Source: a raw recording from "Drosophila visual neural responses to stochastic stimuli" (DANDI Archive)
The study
The authors alter ion channel expression in single cell types of the fly motion-detection circuit and ask how the timing of excitatory and inhibitory inputs relates to the speed tuning of the direction-selective T4 and T5 cells. Mi4 is an inhibitory medulla input to T4.

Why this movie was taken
It is one of many recordings collected to measure responses of one cell type to visual stimuli, in manipulated and control flies. This living female Drosophila carries RNAi against the calcium channel cacophony in Mi4 (Mi4_GC6f_cacRNAi); other files show unmanipulated controls. Two-photon imaging (930 nm) of Mi4 in the optic lobe; one panel, GCaMP6f fluorescence, brighter when calcium rises. No label names the structures in view. The clip is an unselected excerpt (raw frames 6517-7296 of 11577), 0 to 59.69 s, 195 frames, each averaging 4 raw frames (about 0.31 s, taking 13 Hz as the true rate; the series header says 3 Hz), so faster changes are blurred. The stimulus during the clip is not stored. Stored frames appear already motion-corrected, so jumps or black margins can occur; bleaching is uncorrected. Horizontal stripes or uniform flicker are probably stray stimulus light. Smoothed by 1 px, fixed contrast, gamma 0.9, enlarged 2x; scale and orientation unknown.

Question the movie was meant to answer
Does the calcium signal of Mi4 neurons change over time in this fly, and if so where and with what time course?

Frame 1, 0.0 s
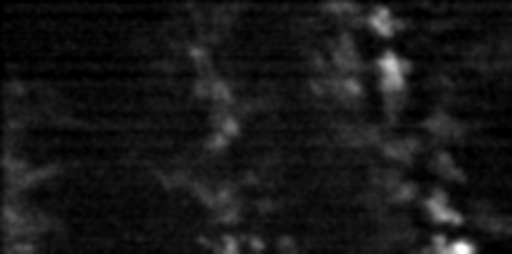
Mi4 neurons are columnar cells of the medulla, one per visual column. From other work, each carries arbors in distal and proximal medulla layers, depolarises to light increments with a fairly slow, sustained response, and releases GABA onto T4 dendrites in layer M10. That delayed inhibition, set against faster excitation arriving at a neighbouring point, helps make T4 direction-selective. Depolarisation opens voltage-gated calcium channels, including cacophony, the Cav2-type channel best known for triggering transmitter release at active zones. GCaMP6f reports the resulting calcium. Here RNAi targets cacophony within Mi4, so the experiment asks whether, where and how quickly calcium still changes; knockdown might shrink or reshape the signal, but one fly without its control cannot show that.

At the start, Mi4 processes are visible as rows of swellings in at least two bands, separated by dim neuropil, probably arbors at different medulla depths, with fainter processes farther off. Swellings in one band are much brighter than those in the other, and neighbours within a band also differ. This gives a baseline, not evidence of activity: higher calcium, more indicator, or better alignment with the focal plane would all look alike. Only changes at the same swelling will separate these.

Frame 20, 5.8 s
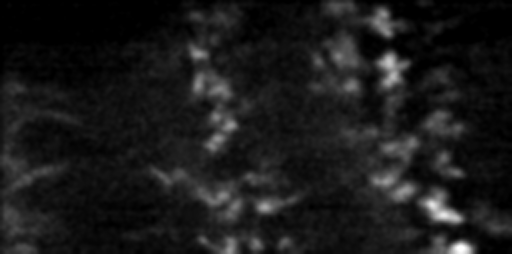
A small group of Mi4 arbors probably raises its calcium between about 3 and 4 s, although tissue movement adds to the change. The varicosity on a thin neurite in the dimmer band gains about fourfold between 2.8 and 4.0 s, and two neighbouring swellings at its level in the brighter band more than double. The strongest swellings and the dimmer band's upper chain only return to about their level at 1.5 s. Each columnar cell sees its own small patch of the visual field, so a light change there would depolarise only some columns.

Movement is also present: thin neurites and the varicosity come into sharp view at 4.0 s, blur at 4.9 s and sharpen again at 5.8 s. Even when blurred, however, the varicosity and the pair stay well above their level at 2.8 s, and at 5.8 s they are as bright as at 4.0 s. A broader brightening at 1.5 to 1.8 s, strongest in the top of the dimmer chain, had partly faded by 2.8 s. The stray-light stripes vanish at 1.2 s, about two seconds before the local rise, perhaps marking a stimulus change whose content is unknown.

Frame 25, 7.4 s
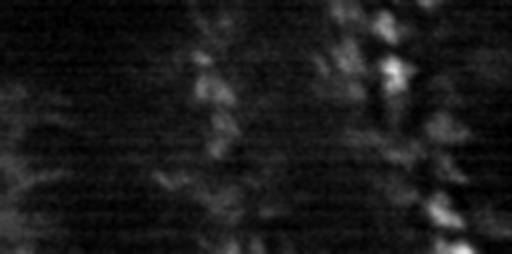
Calcium falls in a small subset of Mi4 arbors while others nearby gain signal, the clearest sign so far of real activity. Two neighbouring swellings in the brighter band, bright at 5.8 s, are clearly weaker by 6.5 s and almost gone by 7.1 s. The varicosity in the dimmer band, roughly level with them, holds until about 6.5 s and then loses most of its signal by 7.4 s. The upper chain of the dimmer band does the opposite: its upper swellings brighten by roughly a third between 5.8 and 6.5 s and are still slightly above their earlier level at 7.1 s. Bleaching or a whole-field focus change therefore cannot explain the local loss, although the wider dimming and blur at 7.4 s do look like movement.

The stray-light stripes return at 6.2 s, just as the fall begins; added light cannot dim arbors, so a stimulus change may have ended the drive to these columns. Probably these cells repolarise, calcium channels close, and pumps and exchangers clear the calcium, followed with GCaMP6f's lag. Arbors at two depths may belong to the same columns, though no connection is traceable. Mi4 calcium signals thus seem to persist despite RNAi, through residual cacophony or other routes.

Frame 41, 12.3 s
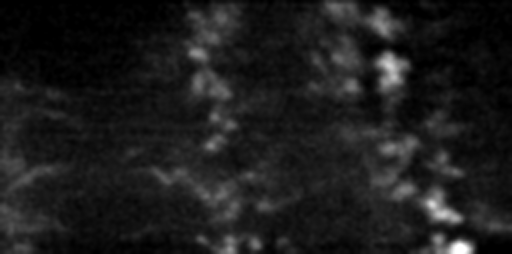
Calcium probably begins to rise again in the local group of Mi4 arbors, after about four seconds near baseline, while other arbors had been gaining. From 7.4 to 11.4 s the varicosity and the paired swellings stay low in mostly sharp tissue. Over the same seconds the strongest swelling above the stalk brightens by about a quarter, the swelling below the stalk nearly doubles by about 9 s, and the upper chain of the dimmer band also gains, so these columns probably depolarise in turn.

Between 11.4 and 12.3 s the pair recovers by nearly half, the varicosity and the arbor beside it gain more modestly, and the strongest swelling starts to fall. Opposite changes of this kind exclude bleaching or a uniform light change as the whole explanation; a small focal shift could contribute. Recurrence at matching places in both bands favours depolarisation of the same few columns, with calcium entering through residual cacophony or other channels.

The stray-light stripes disappear at about 11.4 s, and the background light then fluctuates instead of staying steady. A changing stimulus may therefore have replaced a constant one, but its content is unknown.

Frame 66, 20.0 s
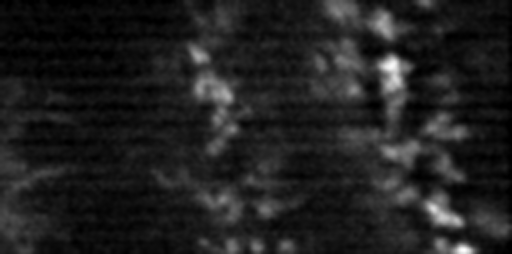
Calcium in the same local set of Mi4 arbors probably completes its rise, falls, and then partly rises once more, so the activity looks recurrent. The varicosity in the dimmer band peaks at 14.5 to 15.1 s, has lost nearly half its signal by 16.0 s and is nearly gone by 17.5 to 18.8 s, while the neighbouring neurite stays visible. The paired swellings at the same level of the brighter band peak over the same seconds and are dim by 17 s, yet the strongest swellings persist. The fall starts shortly before the stray-light stripes return at 16.3 s, so the stripes cannot have triggered its beginning.

Between 19.1 and 20.0 s many arbors brighten together. Both matched sites partly recover, the upper chain of the dimmer band more than doubles, and the strongest swelling, the stalk below it and the swelling beyond the stalk all gain. More columns may be depolarising, but the tissue sharpens abruptly, thin neurites change and structures shift slightly, so a focal change probably adds to this. Intermittent calcium therefore persists despite the RNAi, though how much cacophony remains cannot be judged.

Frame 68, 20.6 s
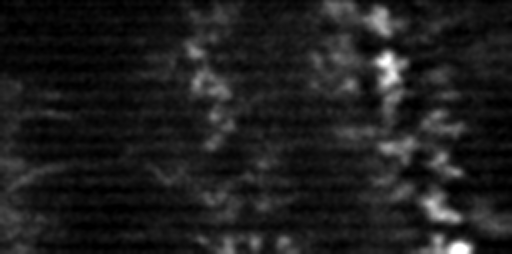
Tissue movement probably accounts for most of this interval, so no new Mi4 calcium event can be established. By 20.6 s the arbors have shifted together by a small amount, the swelling at the far end of the brighter band has come further into view, and the thin neurite beside the dimmer band looks crisper and follows a different visible path. The plane has therefore probably moved slightly through the arbors.

The dimmer band's upper chain, and the arbor and varicosity that had partly recovered at 20.0 s, weaken over these 0.6 s, while the strongest swellings of the brighter band hold steady or sharpen. Calcium clearance could contribute, since GCaMP6f can decay within several hundred milliseconds, but the simultaneous shift prevents a clean separation. The rapid fading of the upper chain weakens the earlier suggestion that more columns were depolarising at 20.0 s; the recurrence at the matched sites rests mainly on the slower cycles before it.

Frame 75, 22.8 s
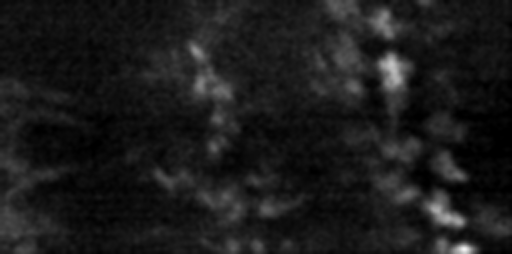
Calcium probably rises again in the Mi4 arbors that have cycled before, just as it falls in others nearby. The varicosity in the dimmer band more than doubles between 21.2 s and its peak near 22.2 s, when a short neurite beside it also becomes visible and the neighbouring arbor brightens. The paired swellings at the same level of the brighter band strengthen by 21.5 to 22.2 s, and the upper chain gains as well. The stalk below the strongest swelling stays bright until 21.2 s, then loses about a quarter in a single 0.3 s step and continues to fade; the swelling beyond it also dims. The strongest swelling itself holds until 22.2 s. Opposite changes with little displacement favour some columns depolarising as others repolarise, though a small focal shift could contribute.

The stray-light stripes vanish at 21.5 s, together with the start of this rise and the fall of the stalk, and the background light begins to fluctuate. A stimulus change may drive both, perhaps through local brightening, or release from surround inhibition in some columns and suppression in others, but its content is unknown. The general blur and dimming at 22.8 s are probably tissue movement, so they should not be read as calcium clearance.

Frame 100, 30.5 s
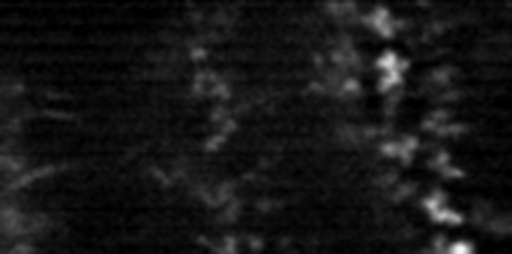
Calcium probably falls in several Mi4 arbors, then rebounds briefly at one of the cycling sites. At 24.0 s the arbors are sharp again and both matched sites are moderately bright, so the blur at 22.8 s was indeed largely movement. The largest loss follows in the dimmer band's upper chain and the stalk, which drop by about half between 24.3 and 25.2 s and stay low, although the lower swellings of the chain and the thin neurites remain crisp. The paired swellings also fade, losing about half by 26.5 s, and the varicosity loses about a quarter.

The varicosity then doubles to a peak near 27.4 s with its short neurite in view, and is nearly lost by 29.8 to 30.5 s in sharp tissue. The pair shows little of this rebound, so the two sites do not always act together. Meanwhile the swelling just below the stalk, dim at 25.2 to 26.8 s, is brighter from 27.4 s and brightest near 30.8 s. Opposite changes between neighbours probably reflect columns repolarising and depolarising separately, although a focal shift could contribute.

The decline begins before the stray-light stripes return at 26.5 s and the rebound occurs with them present, which weakens a simple link between stripes and calcium.

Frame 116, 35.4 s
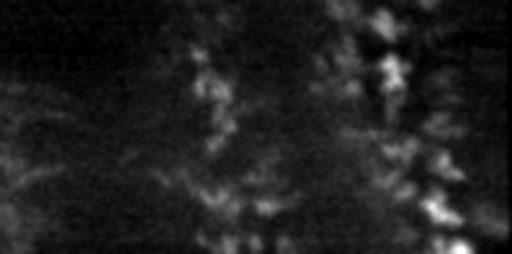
Calcium probably rises again in the same Mi4 columns. The paired swellings in the brighter band are almost lost at 31.4 s, begin to return at 32.0 s, are both clear by 32.9 s and stay visible through 35.4 s. The varicosity at their level in the dimmer band follows about half a second later: it gains some three-quarters between 32.9 and 33.5 s while the strongest swelling is unchanged, which favours calcium entry over a focal shift. It then loses about 40% by 34.5 s and is bright again by 34.8 to 35.4 s, so the elevation is uneven; blur near 33.8 s explains only part of the dip. The neighbouring arbor is also brighter by 35.4 s. The upper chain of the dimmer band instead flickers, probably mainly from movement.

The stray-light stripes are gone by 32.3 s, as the rise begins, and the background light fluctuates from then on. This is the fourth such pairing, about ten seconds after the last, so a stimulus epoch plausibly depolarises these columns. It partly restores the link I had doubted, although the rebound near 27.4 s occurred with stripes present. Recurrent calcium signalling thus continues despite the RNAi.

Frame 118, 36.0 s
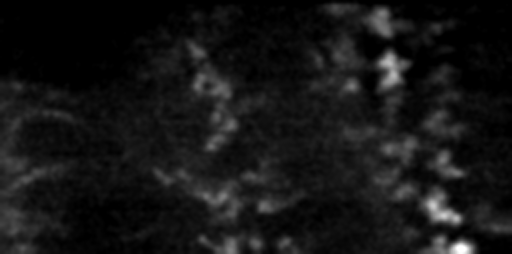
No separate Mi4 calcium event can be established over these 0.6 s; a loss of background light and a small tissue movement probably explain most of the change. Almost every arbor dims together, including the strongest swellings, the stalk below one of them and the varicosity that had been rising. The near-empty area beyond the neuropil darkens as well, so part of the loss cannot be calcium and is probably stray stimulus light falling.

The arbors meanwhile become crisper: the dimmer band's upper chain resolves into fine branches around a dark gap, and a curved neurite far from both bands emerges, so the plane or its steadiness has also changed. The varicosity fades noticeably, and its columns may be starting to repolarise. A darker stimulus would be expected to reduce calcium in ON-responding Mi4 cells, but the stimulus is unknown. The paired swellings remain visible, so the rise that began near 32 s has not clearly ended.

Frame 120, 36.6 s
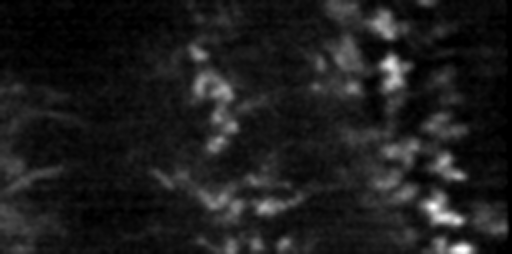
The Mi4 columns that have been cycling probably still hold raised calcium, and movement with returning stray light explains most of the change. The arbors blur together at 36.3 s and are sharp again by 36.6 s, so the brain has passed briefly through a slightly different plane. The area beyond the neuropil, almost empty at 36.0 s, is faintly lit again with weak stripes, which accounts for part of the general recovery.

The varicosity in the dimmer band regains its brightness and the paired swellings at its level remain visible, so my suggestion at 36.0 s that these columns were starting to repolarise is not supported. Small swellings in the cluster beside the brighter band also stand out more, but focus could do this.

With the plane sharp, a faint neurite can be followed from the varicosity partway toward the paired swellings. This fits arbors of one column at two depths, although the connection is not complete.

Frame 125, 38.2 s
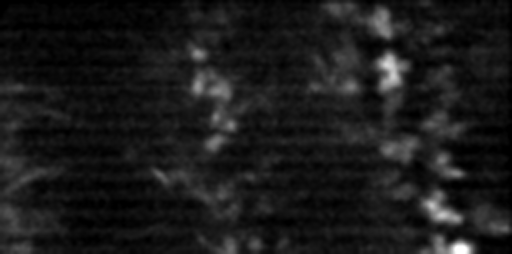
Calcium is falling in the recurrent Mi4 columns, and this is one of the cleanest declines so far. The varicosity in the dimmer band weakens steadily from 36.9 s, is dim by 37.5 s and is almost lost by 38.2 s. The paired swellings at its level fade over the same second or so, one nearly vanishing and the other leaving a weak remnant, and the arbor beside the varicosity dims too. The upper chain and the strongest swellings lose much less, and a nearby thin neurite stays sharp, so neither bleaching nor a whole-field focus change explains the local loss.

These cells are probably repolarising, with calcium clearance and GCaMP6f decay setting how fast the signal can fall. The stray-light stripes strengthen at 36.9 s, as the fall starts; added light cannot dim arbors, so a stimulus switch ending the roughly five-second elevation is plausible. Unlike the decline near 25 s, this one does not clearly precede the stripes.

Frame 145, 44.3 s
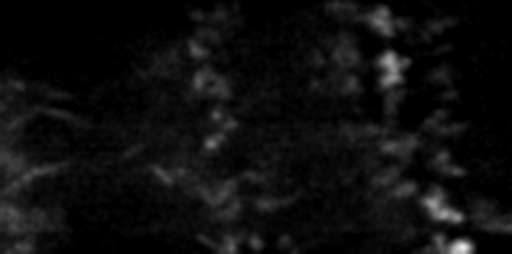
Calcium probably rises again in the recurrent Mi4 columns, about ten seconds after the previous rise, as it falls in neighbouring ones. The varicosity in the dimmer band and the paired swellings at its level are low at 39.1 s, and the varicosity recovers slightly by 41.2 s. The pair is clearly brighter at 42.2 s; the varicosity follows about a second later, nearly doubling to a peak at 43.1 to 43.4 s. The swelling below the stalk does the opposite: it is bright from 39.4 to 41.5 s, drops by a third at 41.8 s and has lost more than half by 43.4 s. The upper chain of the dimmer band also loses about half between 41.2 and 42.2 s, partly with some blur. Neighbouring columns therefore probably depolarise and repolarise at different times.

The stray-light stripes vanish at 41.8 s, repeating the pairing near 12, 21 and 32 s, and the background light fluctuates again. This strengthens the case for a repeating stimulus that raises calcium in some Mi4 columns and lowers it in others, despite the RNAi. At 44.3 s almost every arbor and the background darken together, as at 36.0 s, so lost stray light explains part of this dimming. The varicosity had already weakened from 43.7 s, but lasting repolarisation is not established; the paired swellings remain visible.

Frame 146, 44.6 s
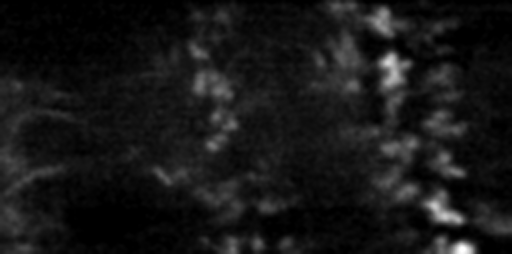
No separate calcium event in the recurrent Mi4 columns can be established over these 0.3 s; the near-simultaneous recovery of most arbors is more probably movement plus returning stray light. The strongest swellings, the stalk below one of them, the cluster beside the brighter band and its outer swellings all brighten together, whereas earlier calcium rises were confined to a few sites and took about a second.

Background light returns only weakly and unevenly, and some arbors gain more than it does, so added light alone is not enough. Thin neurites far from both bands follow slightly different visible paths, and the dimmer band's chain changes its outline, as expected if the plane has moved through the arbors. Synchronous calcium entry could add to the gain but cannot be separated from this.

The quick rebound suggests that much of the dimming at 44.3 s was not calcium clearance, so it does not mark the end of the current elevation.

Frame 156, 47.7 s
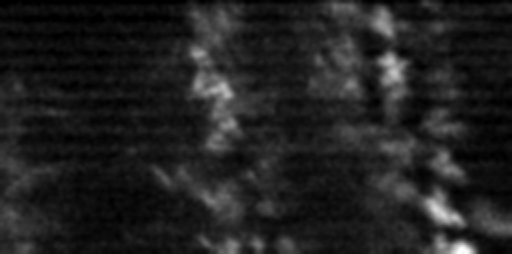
Calcium probably falls at one of the two recurrent Mi4 sites but persists at the other. The varicosity in the dimmer band is still bright at 45.5 to 45.8 s, with its short neurite visible, weakens by 46.2 s and is faint from 46.8 to 47.7 s, about five seconds after the rise began. The paired swellings at its level dip at 46.5 s, when most arbors dim, but are back by 46.8 s and stay raised. The arbor beside the varicosity also stays visible. Thin neurites remain sharp at 46.8 s, so a local repolarisation with calcium clearance explains the varicosity's loss better than a focal shift. Because the pair does not share it, the two sites need not belong to the same column. The stray-light stripes return at 46.8 s, shortly after the varicosity starts to weaken.

The dimmer band's upper chain then more than doubles between 46.8 and 47.7 s, resembling 20.0 s. Its separate swellings merge and new arbor appears above them while distant neurites fade, so the plane has probably moved. The strongest swellings change little, however, so added calcium entry in the chain's columns is also likely.

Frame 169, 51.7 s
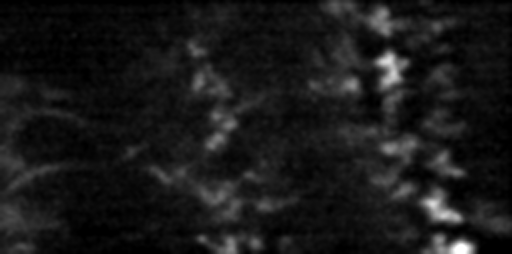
Calcium probably rose in the columns feeding the dimmer band's upper chain and has now fallen back. The chain stays bright from 47.7 to 49.8 s, more than twice its level at 46.8 s, with its swellings separate and sharp at 48.3 and 49.8 s, then fades over about two seconds. Its upper swellings lose most and the two at its lower end much less, while distant neurites are crisp at 51.7 s. Bleaching or simple defocus fits poorly, so calcium entry looks the better explanation, although a focal shift may have added to the onset. The strongest swelling and the stalk below it also rise, peaking near 49.2 to 49.8 s, and then decline, with the stalk losing over 40% by 51.1 s.

The recurrent varicosity begins to recover from about 48 s, doubles by 50.8 s with its short neurite visible, and has slipped back by 51.7 s. The paired swellings at its level stay raised and are strongest near 49.2 s. All this happens while the stray-light stripes are present; they fade only at 51.7 s, so their loss did not trigger this rise. Columns active at different times would fit a stimulus that reaches different parts of the visual field in turn, or activity not locked to the stripes at all.

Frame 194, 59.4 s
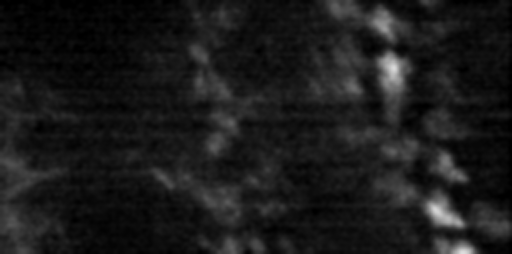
Calcium probably completes another cycle in the recurrent Mi4 columns, again about ten seconds after the last. The varicosity in the dimmer band and its short neurite brighten sharply at 52.3 s, as do the paired swellings at their level, and both sites stay high to 53.5 s. The varicosity loses about half by 54.2 s; the pair dims too but lingers until 55.7 s. Both are nearly lost at 56.9 s, when blur exaggerates the fall. At 58.2 s the tissue is sharp again, and both sites have recovered only to about half their peak, so repolarisation and calcium clearance remain the better explanation.

The swelling below the stalk fades through these seconds, is lowest at 56.6 s and more than doubles by 57.8 s. The strongest swelling also gains about half between 56.9 and 58.2 s, well beyond what the pair regains.

The stray-light stripes vanish at 51.7 s, just before the sharp rise, and return at 56.9 s, some three seconds after the varicosity had fallen but together with the gain around the stalk. This supports a repeating stimulus that reaches neighbouring columns in different phases. The general softening at 59.4 s is probably movement. Mi4 calcium thus keeps cycling locally despite the RNAi; whether its size or timing is altered requires controls.

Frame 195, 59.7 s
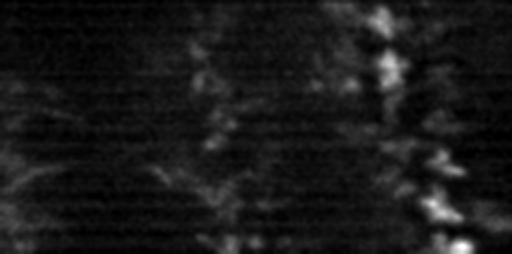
No new Mi4 calcium event can be established over these last 0.3 s; the tissue probably returned to a sharper plane, confirming that the softening at 59.4 s was largely movement. Far neurites become crisp and the strong swellings regain defined edges together. The haze in the brighter band near the paired swellings' level resolves into small, weak swellings, but one standing out more clearly need not mean calcium entry. The stalk thins and its strong swelling dims slightly, again without a clear local response. The varicosity site in the dimmer band stays faint despite the sharper view, so the recurrent columns are probably still near baseline after the last elevation.

Over the minute, Mi4 calcium probably changed locally, with elevations of several seconds recurring about every ten seconds and some neighbouring arbors changing oppositely. Residual cacophony or other calcium routes could support this, but the knockdown's effect cannot be judged without controls and the stimulus record.

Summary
Mi4 neurons are columnar medulla cells that, from other work, depolarise to light increments (PMC8891015) and supply GABAergic input to the base of T4 dendrites (PMC5435463). Depolarisation admits calcium through voltage-gated channels, and GCaMP6f reports it. In this fly, RNAi targets the channel cacophony.

A small set of Mi4 arbors, a varicosity in the dimmer band and paired swellings at its level in the brighter band, repeatedly gained and lost signal. They probably rose near 3.5, 12 to 14.5, 21.5, 32 to 33.5, 42 to 43 and 50.5 to 52.5 s. The varicosity fell near 7, 16, 25, 37.5, 46 and 54 s, and had an extra peak near 27.4 s. The pair usually followed, but stayed raised after 46 s. The swellings around the stalk, including the strong one above it, tended to do the opposite. The dimmer band's upper chain had its own elevation from about 47.7 to 49.8 s.

The stray light alternates every five seconds or so between a steady state with stripes and a stripe-free state in which it fluctuates about three times more. This suggests a repeating stimulus: a constant display, then a changing one. Movement and background light caused many tissue-wide changes, including those at 36.0, 44.6 and 59.7 s.

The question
This movie answers the question partly. Mi4 calcium probably does change over time, locally, in a few arbors at two levels. It rises over about one to three seconds, stays raised for two to six seconds and recurs about every ten. Five of the six stripe-free epochs were brighter than the following striped epoch at the varicosity and also at the pair; the exception was the striped epoch from 46.8 s. The best evidence is the rise at 2.8 to 4.0 s, the falls at 6.5 to 7.4 s and 36.9 to 38.2 s, and the cycle at 52.3 to 54.2 s. The varicosity varied about fourfold and the pair more than twofold, while distant neurites did not follow the cycle, and overall brightness did not decline, against bleaching or simple defocus. Individual rises and falls did not always match the stripes. Small focal shifts remain a concern, fast kinetics are blurred, and the knockdown's effect cannot be judged from this fly without matched controls and the stimulus record.

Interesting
1. Neighbouring arbors changed oppositely. The strong swelling above the stalk and the swelling below it were brighter in all six complete or partial striped epochs that followed a stripe-free one, by roughly a sixth and a quarter, while the varicosity and pair were usually brighter without stripes. Columns might see different stimulus phases, or surround inhibition might suppress neighbours. Confidence is moderate for the opposition, low for the cause. Mapping receptive fields with local flashes, with and without a surround, would separate these.

2. Matched sites in the two bands mostly changed together, perhaps as arbors of the same columns, although no complete neurite joined them and they parted near 27 and 47 s. If they are one column, calcium can differ between compartments, and cacophony loss might affect them differently. Confidence is moderate for the shared timing, low for shared identity. Single-cell labelling with imaging at both depths, in knockdown and control flies, would test this.

3. The strongest swellings never lost their signal, but they were not all alike: those at the far end of the brighter band showed no consistent cycle, whereas the one above the stalk drifted up and down by more than half. The steadier ones might hold tonic calcium, express more indicator, or belong to columns the stimulus missed. Confidence is moderate for the difference, low for the cause. A calcium-independent red reference, darkness and full-field flashes would distinguish these.

